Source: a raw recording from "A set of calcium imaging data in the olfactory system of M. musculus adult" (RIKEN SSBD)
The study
The authors use in vivo two-photon GCaMP imaging in adult mice to record sensory neurons, their axon terminals in glomeruli, and mitral/tufted cells, during nasal airflow and during odors.

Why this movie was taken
It is one of many recordings, trial 3 at airflow rate 50 (probably mL/min) in field anterior1; the series also has rates 100, 200 and 300, with repeated trials. It was not chosen for what it shows and may be uneventful. GCaMP (variant not recorded) in olfactory sensory neuron axon terminals brightens when calcium rises. Both panels show the same 509 x 509 µm field, 1.99 µm per pixel. Left: fluorescence in gray, fixed contrast. Right: dF/F against the mean of 0-9 s: black no change, red to yellow to white increase, blue to cyan decrease. 104 frames, 0.429 s apart, 0.0 to 44.2 s, as a 3-frame running mean. Airflow times are not recorded; onset near 13 s is inferred from sampled trials of the series, and the end is unknown. No motion or bleaching correction; detector offset is not subtracted. The scan cannot resolve sniffs, and fast flicker or banding may be aliasing.

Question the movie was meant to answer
Does nasal airflow at this rate change calcium in the sensory axon terminals, and if so when and in which glomeruli?

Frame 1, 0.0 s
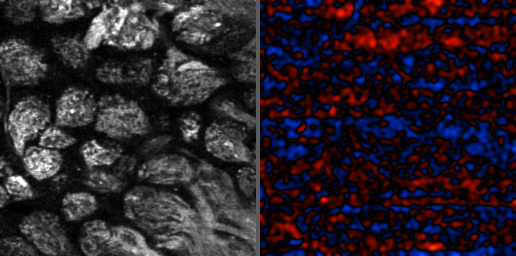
Olfactory sensory axons end here in glomeruli on the surface of the olfactory bulb. Their GCaMP-filled terminals form some two dozen rounded territories, mostly about 60-120 µm across, and axon bundles of the nerve layer sweep in as streaks beside the large glomeruli at one corner of the field. The dark gaps are unlabelled, and probably hold juxtaglomerular cell bodies, glia and vessels. From other work, each glomerulus collects axons from neurons expressing one odorant receptor. Spikes arriving from the nose open presynaptic calcium channels, and the calcium drives glutamate release onto mitral, tufted and periglomerular cells. Some sensory neurons also respond to mechanical force through the cAMP pathway that serves odor transduction, so airflow alone might excite certain glomeruli. That is what this trial tests, at a low flow rate.

The terminals are now in their pre-stimulus state. Glomeruli differ in resting brightness, which mixes indicator level, axon density and resting calcium, so a bright glomerulus is not necessarily an active one. Changes from baseline form weak horizontal bands that cross glomeruli and gaps alike, as scan noise or aliased fluctuation would, and no glomerulus stands out as a unit. Breathing may already drive some terminal activity, but this scan cannot resolve it.

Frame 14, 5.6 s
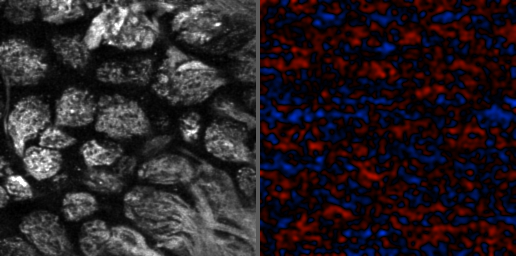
The sensory terminals stay at rest over these first seconds: no glomerulus raises or lowers its calcium as a unit. The closest candidate is a faint rise around the cluster of medium-sized glomeruli at the left side of the field near 1.7-2.6 s. It spreads across neighbouring glomeruli and the gaps between them, is partly prolonged by the running mean, and is gone by 3.9 s, so it does not qualify as a response.

This steadiness does not mean the axons are silent. Each glomerulus pools thousands of axons, so their sparse, unsynchronised spontaneous spikes would probably blend into a steady calcium level. Any tonic drive from breathing would also be hidden, because these seconds belong to the baseline itself. The glomerular outlines and axon bundles hold their position, so the tissue is stable enough for a later change confined to one glomerulus to be credible.

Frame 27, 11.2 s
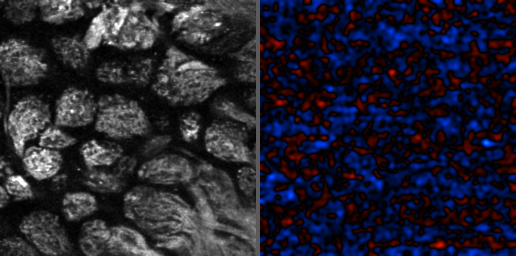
The sensory terminals remain at rest, with no glomerulus showing a calcium change that lasts, so the receptor neurons feeding this field are probably not yet receiving a new synchronised drive. The nearest candidate comes near 8.6-9.0 s, when a faint rise of about 4% lies over the bright round glomerulus in the left-hand cluster, with a second over a glomerulus at the opposite side of the field. The small glomerulus touching the round one does not share it. Both rises sit in the same scan band and have faded by 10.3 s, so aliased fluctuation explains them better than a burst of axonal spikes.

From 9.4 s the field leans about 1% below baseline, across glomeruli and gaps alike. Mild bleaching or a small drift in focus or detection could do this, and a slight fall in tonic, breathing-driven calcium cannot be excluded. Airflow has probably not begun, so this slight dimming is the reference for judging any later response.

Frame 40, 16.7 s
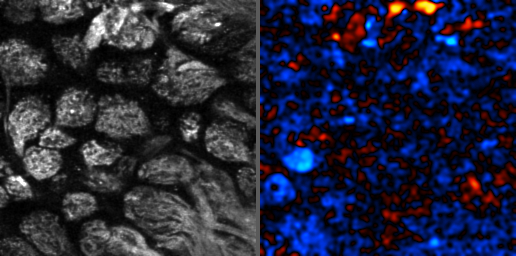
Sensory axons feeding a subset of glomeruli now fire together, at about the time airflow is thought to begin. At 12.9 s no glomerulus stands out. The corner glomerulus rises from 13.3 s, by well over half its baseline. By 13.7 s the small one touching the bright round glomerulus, a medium one nearby, the large fibrous one and patches among the axon bundles follow, peaking roughly 20-35% up near 14.6 s. The far-edge glomerulus, the larger one beside it and patches along the upper edge join by 14.2-15.0 s. Delays of one frame may be scan order, but the upper edge peaks later, near 15.4 s, and is still high at 16.7 s, when most others are nearly at baseline. Other trials of this field brighten the same places at the same time, so noise or chance movement is unlikely. Receptor adaptation, presynaptic inhibition or a brief stimulus could each end the rises, and trace odor could mimic a mechanical response.

The bright round glomerulus and its neighbour instead lose calcium, more slowly, and are still falling at 16.7 s, as is a larger glomerulus in the same corner. Bleaching would not pick these out beside a rising one. The loss also recurs in other trials, so their axons probably lost tonic drive or came under presynaptic inhibition.

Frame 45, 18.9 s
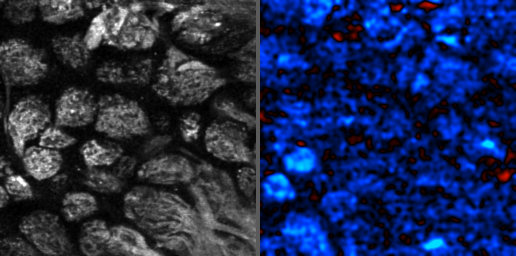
The excitation in most of this subset has ended, while the suppression elsewhere persists. Calcium in the axon bundles and large fibrous glomerulus returns to baseline by about 17.6 s, and the corner glomerulus dips slightly below. Gains along the upper edge shrink to remnants by 18.9 s. They decay slowly in other trials too, which favours slow calcium decay over chance movement, although the paired losses there leave a small depth shift possible. In a rate-300 trial of this field the same glomeruli stay excited until about 24 s. If the timing is shared, airflow is still on here, and adaptation or presynaptic inhibition has ended the weaker response.

The bright round glomerulus has nearly levelled off below baseline. Its neighbour, whose loss is weakest at the centre, and the larger glomerulus in that corner fall further. A compact patch at the edge of the axon bundles is now about 20% below unresponsive glomeruli, and this too recurs in other low-rate trials. Less tonic drive from the nose would fit, as would presynaptic inhibition through GABA-B and D2 receptors, but the movie cannot choose. The whole field also drifts down, so part of the loss may be bleaching or focus drift.

The far-edge glomerulus, excited since about 15 s, stays some 7-10% above unresponsive glomeruli, so it may hold a sustained weak response.

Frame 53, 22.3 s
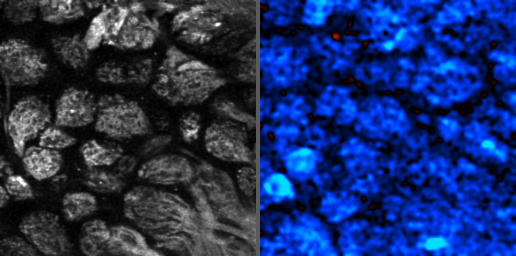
The sensory terminals show no new shared excitation, and their signal now falls more widely. Until 21.0 s small gains and losses are mixed; by 21.9-22.3 s many glomeruli sit about 12% below baseline together. Bleaching alone should not act this abruptly. The other rate-50 trials of this field lack this broad fall, so it is probably not part of the airflow response. A slow loss of breathing-driven input could do it, but so could a focus shift, a change in blood absorption or in illumination. Outlines stand out from the gaps partly because unsubtracted detector offset mutes change there.

The bright round glomerulus, its neighbour and the larger glomerulus in that corner remain some 5-10% below the unresponsive glomeruli, and the compact patch beside the axon bundles deepens to nearly 30% below them. Lasting loss of drive or presynaptic inhibition therefore remains plausible at these places.

The visible gain at the far-edge glomerulus ends near 21.0 s only because the whole field dims; its axons still sit about 8% above unresponsive glomeruli. Another gain, at the end of the oval glomerulus beside the axon bundles, peaks near 20.2-20.6 s and fades, too small and brief to call a response. The upper-edge gain regrows a little, then shrinks.

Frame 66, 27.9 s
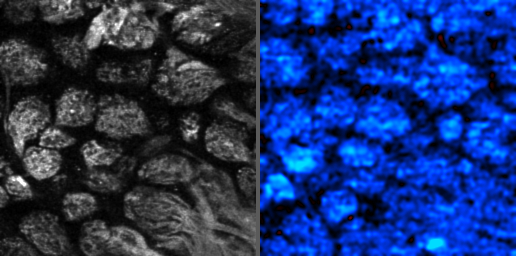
The sensory axons show no new shared excitation, and much of the local suppression is lifting. The bright round glomerulus stays low, but its neighbour, strongly suppressed until 24.9 s, partly recovers from 26.2 s and by 27.9 s is level with unresponsive glomeruli, even as the surrounding field deepens. The larger glomerulus in the same corner recovers with it. That opposite course argues against bleaching there and would fit drive returning or presynaptic inhibition easing. It follows the time, about 24-25 s, when excitation collapses in a rate-300 trial of this field, so it may mark the end of airflow, though the end is unrecorded here.

Elsewhere, the broad fall is slightly shallower at 24.9 s and deepens again by 27.0-27.9 s, in many glomeruli together. This wavering fits slow focus, blood-absorption or shared-input changes, perhaps on top of bleaching, better than bleaching alone.

A patch of loss within the larger glomerulus beside the far-edge one fades by 27.9 s, as does the visible gain at the far-edge rim. Other low-rate trials show a loss in this same patch, and the far-edge glomerulus still sits several percent above the unresponsive ones, so local change in axons explains both at least as well as tissue displacement.

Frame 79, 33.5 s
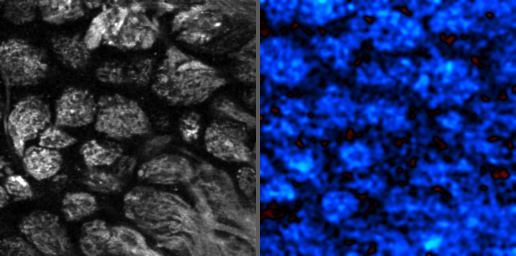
The sensory terminals show no new excitation; many glomeruli stay below their early baseline, but the shared loss wavers and ends shallower. It eases at 29.6 s, deepens again by 30.9-31.8 s and eases by 33.5 s across much of the field. Irreversible bleaching cannot reverse like this, though it may lie beneath slow changes in focus, blood absorption or breathing-driven input. The scattered gains at 33.5 s lie mostly in the dark gaps and do not fill glomeruli, so they look like noise, not terminals firing.

Local suppression has mostly ended. The bright round glomerulus still looks dim, deepest near 31.8-32.6 s, but it is now only about 1-3% below unresponsive glomeruli, and its neighbour and the larger glomerulus in that corner have rejoined them. Because this recovery is measured against glomeruli sharing the same dimming, a field-wide focus change does not explain it; returning tonic drive or waning presynaptic inhibition would.

The compact loss at the edge of the axon bundles persists without filling a glomerulus but has roughly halved. It follows the same course in other low-rate trials and the tissue shows no matching sideways shift, so local suppression of those axons explains it better than chance displacement.

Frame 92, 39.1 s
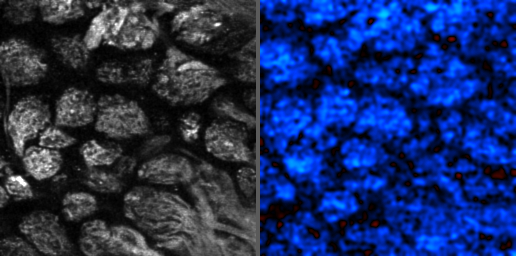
The sensory terminals still show no new excitation. Their shared loss deepens once more, to about 15% near 35.2-36.5 s when glomerular outlines are clearest, then eases by 38.2-39.1 s, most visibly over the axon bundles and the oval glomerulus beside them. With the earlier easings near 24.9, 29.6 and 33.5 s, the dips recur every 4-5 s or so, too few and too small to establish a rhythm. Breathing aliased by the scan, as neural drive or tissue movement, or a slow vascular or focus oscillation could produce them more readily than repeated inhibition of so many glomeruli.

The bright round glomerulus stays below baseline, but by 39.1 s its loss is milder and lies only slightly below that of its neighbours, so most of its dimness is now the shared kind.

The compact loss at the edge of the axon bundles largely fades after 37.3 s, completing its slow recovery. A spot of loss inside the larger glomerulus beside the far-edge one returns at 36.0-37.3 s and fades without filling it. Other trials show loss at the same spot, so a few of its axons or a small depth shift could be responsible; the movie cannot choose.

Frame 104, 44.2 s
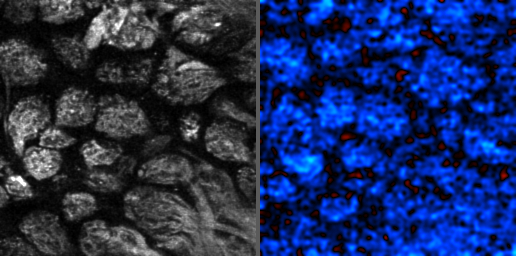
The sensory terminals end the trial without renewed excitation, still mostly below their early baseline. The shared loss has shrunk to about 10% by 40.3-41.6 s, eases a little further by 42.5-43.3 s, then partly deepens in several glomeruli by 44.2 s. Since much of the earlier loss has reversed, bleaching can account for only part of it. Scattered gains lie mostly in dark gaps and look like noise.

The bright round glomerulus stands out again as the field eases at 42.5-43.3 s, some 4-6% below unresponsive glomeruli, so its axons have not clearly regained their tonic drive. Lasting loss of input or presynaptic inhibition remains plausible, as does local focus change. Its former partner in suppression, the small bright neighbour, is level with the rest of the field.

The best evidence for an airflow response remains the brief rise in a subset of glomeruli near 13.3-15.4 s, with the slower loss in the round glomerulus, its neighbours and the compact patch. Three other rate-50 trials of this field repeat both patterns, so the responses are reliable. Their cause is still inferred, because airflow times are unrecorded and no trial without airflow has been compared.

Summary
Sensory neurons in the nose send axons to glomeruli, where spikes admit calcium and release glutamate onto bulb neurons. From other work, each glomerulus pools axons sharing one odorant receptor, and some of these neurons also respond to mechanical force.

From 0 to 12.9 s, no glomerulus held a calcium change as a unit. From 13.3 s, axons of a subset brightened together: the corner glomerulus by well over half, and the small one touching the bright round glomerulus, a medium one and the large fibrous one by roughly 20-35%. Most fell nearly to baseline by 16.7 s; patches along the upper edge peaked later, near 15.4 s, and decayed more slowly. The bright round glomerulus, its small neighbour, a larger glomerulus in that corner and a compact patch beside the axon bundles instead dimmed. The neighbour and the larger glomerulus recovered near 26-28 s, the compact patch more slowly; the round one stayed slightly low. From 21.9 s the whole field also lost about 10-15%, wavering and partly reversing by 44.2 s. Other rate-50 trials lack this loss, so focus, blood absorption, illumination or a change in shared drive is likelier than an airflow response.

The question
Yes, probably: sensory terminals changed calcium at the inferred airflow onset. None stood out at 12.9 s, several filled their outlines at 13.7-15.0 s, and most had nearly recovered by 16.7 s, while others lost signal until about 25 s. Three other rate-50 trials repeat the same gains and losses in the same places. A rate-300 trial shows larger gains that last until about 24 s, which suggests that airflow ran from about 13 to 24 s if the schedule is shared. Airflow itself as the cause is not proven: its timing is unrecorded, trace odor is possible, and no trial without airflow was compared. No glomerulus shows a clear off-response.

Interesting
1. Touching glomeruli changed in opposite directions from about 14 s, in every trial compared. Confidence in the pattern is high, in the mechanism low. Presynaptic GABA-B inhibition is reported to act largely within a glomerulus (PMC7335155), so inhibition by an active neighbour is not the obvious explanation; the receptors may instead differ in how airflow changes their tonic drive. Imaging the neurons in the nose, then GABA-B and D2 blockers, would separate these.

2. Suppression outlasted excitation. The small neighbour and the larger corner glomerulus stayed low until about 25 s and rejoined the unresponsive glomeruli by 27.9 s, while most gains were gone within about 3 s. Suppression may follow the whole airflow period and excitation mainly its onset. Confidence is moderate. Recorded flow of varied duration and a calcium-insensitive reference fluorophore would test this.

3. The brief excitation at this rate, against lasting excitation at rate 300, suggests that receptor adaptation or presynaptic inhibition curtails weak drive but not strong drive. Confidence is low to moderate, since only one rate-300 trial was compared. Faster imaging with respiration, and mice lacking the olfactory CNG channel, would help.

